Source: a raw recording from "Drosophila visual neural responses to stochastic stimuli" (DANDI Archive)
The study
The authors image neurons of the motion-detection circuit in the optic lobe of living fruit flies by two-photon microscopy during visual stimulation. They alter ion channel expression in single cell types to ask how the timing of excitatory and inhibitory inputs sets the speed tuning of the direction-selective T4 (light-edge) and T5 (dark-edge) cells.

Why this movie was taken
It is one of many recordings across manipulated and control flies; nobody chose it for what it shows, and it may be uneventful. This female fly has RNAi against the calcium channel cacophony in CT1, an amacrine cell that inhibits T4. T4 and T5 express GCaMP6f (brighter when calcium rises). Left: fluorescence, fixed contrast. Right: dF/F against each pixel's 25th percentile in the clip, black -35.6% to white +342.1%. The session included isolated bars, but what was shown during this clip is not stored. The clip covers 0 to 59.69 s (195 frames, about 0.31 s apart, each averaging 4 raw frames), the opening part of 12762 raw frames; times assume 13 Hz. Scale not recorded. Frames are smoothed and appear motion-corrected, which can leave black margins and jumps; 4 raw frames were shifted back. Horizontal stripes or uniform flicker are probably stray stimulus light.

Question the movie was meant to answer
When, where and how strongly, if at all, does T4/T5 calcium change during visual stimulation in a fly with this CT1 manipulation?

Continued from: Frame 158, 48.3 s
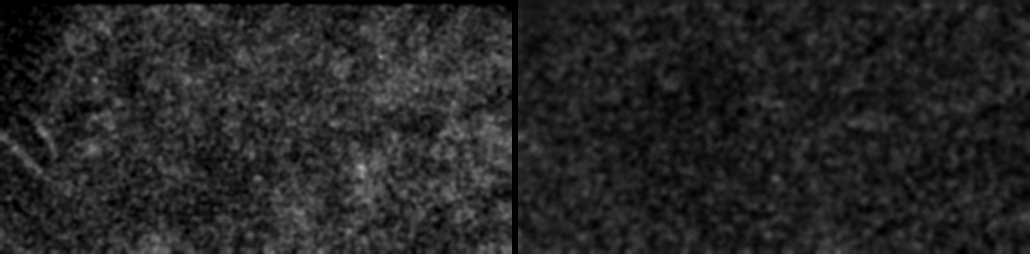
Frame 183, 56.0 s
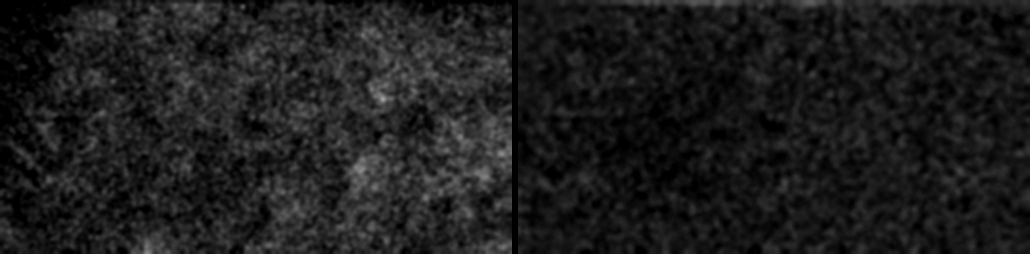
The T4/T5 population stays at rest for another eight seconds, so no group has responded clearly since the last haze faded. No site that responded earlier rises above the grain of the dF/F map. The resting profile in the neuropil flickers and is more diffuse by 56.0 s, while a spot nearby becomes clearer, but neither has a distinct dF/F rise. A thin strand faintly visible at 54.8 s is gone at the next view and is too weak to call a response.

The flanking fibres fade at 56.0 s, and the dF/F strip along one margin fits a small tissue shift at the motion-correction border, not calcium entry.

Such a long silence, after several strong responses, suggests that effective drive is absent. Stimuli outside these receptive fields could do this as well as a pause. Weaker, brief responses could still have been missed. Weakened CT1 output evidently leaves resting activity low here, but its effect on driven responses remains untested.

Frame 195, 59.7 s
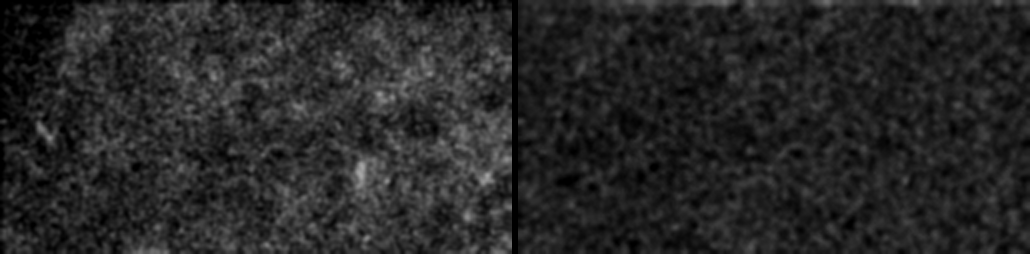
The T4/T5 population shows no local response to the end of the clip. The sites of the older band, the second group and the wave at 33 s all remain within the grain of the dF/F map. In the last second the whole field rises by about 10-20 points, and the nearly tissue-free corner brightens slightly with it, so this is probably stray light returning rather than calcium entry.

The small resting profile is compact with a short tail at 56.6 s, diffuse around 57-58 s, and elongated at 59.7 s, but shows no matching dF/F rise. Small tissue movements, sampling different slices of the same process, explain this better than calcium entry. The flanking fibres reappear by 57.2 s after fading at 56.0 s, so the tissue stays near its usual plane and the silence is probably real. Two other flies with the same knockdown respond at about 57-59 s, so a stimulus may have been on here but outside these cells' receptive fields.

Over the minute, these cells gave a prolonged local elevation, a travelling response, a weak local reactivation and a second wave in the opposite direction, then fell quiet. Weakened CT1 output therefore leaves them able to respond strongly and return to rest. Whether it changes response size, duration or speed tuning needs stimulus timing and matched control flies.

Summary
T4 and T5 neurons compute motion direction from excitation and inhibition that differ in timing. GCaMP6f reports their calcium, here in a fly whose CT1 cells, with less cacophony, probably release less GABA. The population began near rest. By 1.2 s a local group of processes was active; its signal climbed to a plateau near 140% dF/F, widened into a band from about 9.5 s, peaked at 12-13 s near 270% in the core, and then fell slowly, reaching rest at about 24 s. From 13.2 s a second group gave a brief response that travelled along a narrow strip away from the band, exceeded the dF/F ceiling at 14.2 s, and shut off in the same order by about 15 s. The band reactivated weakly at 24-28 s. From 32.9 s a second wave ran the opposite way along an adjacent strip, passed the ceiling at 33.8 s, and entered the band by 34.8 s; its haze faded over several seconds, slowest beside the flanking fibres. No clear response followed to 59.7 s.

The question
The movie answers this partly. Calcium does change, locally and by different amounts: a sustained elevation of roughly 60-150% in the older band's core from 1.2 s, stepping to over 200% at 12-13 s; two travelling responses above 342% (13.2-14.8 s, and 32.9-34.8 s in the opposite direction); and a weak local one of about 55 points (24-28 s). Nothing clear occurs at 46-48 or 57-59 s. Apart from the first ten seconds, these times match responses in other flies of the study, including genetic controls, so the waves and the weak reactivation were probably evoked by a shared stimulus sequence, though it is not stored. T4 cannot be separated from T5. The controls examined also show strong waves, so the waves are not an effect of CT1 knockdown in themselves; a few flies cannot show whether their size, duration or tuning differs.

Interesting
1. Two waves crossed the neuropil in opposite directions, in adjacent strips that overlapped very little. This probably reflects bars moving in opposite directions across retinotopic terminals of two subtypes in neighbouring layers. I am confident of the directions and the separation, and moderately confident of the cause. Logged bars in both directions, with markers for each subtype, would test it.

2. One group stayed raised for over 20 s, while the strips switched on and off within about two seconds. Two other flies with the same knockdown and a control were much quieter at 2-8 s, so this may be spontaneous or tonic drive particular to this fly rather than a CT1 effect. Resting structures elsewhere kept their pattern, which argues against wholesale refocusing, but small movements reshaped the detail. Confidence is low to moderate. Recording in darkness with a calcium-insensitive red reference would test it.

3. These cells did not respond at 46-48 or 57-59 s, when other flies did. The bars may have missed their receptive fields, which I think likelier, or excitability may have changed with behavioural state. Confidence is low. Mapping receptive fields and repeating identical bars while tracking the fly's walking would separate these.

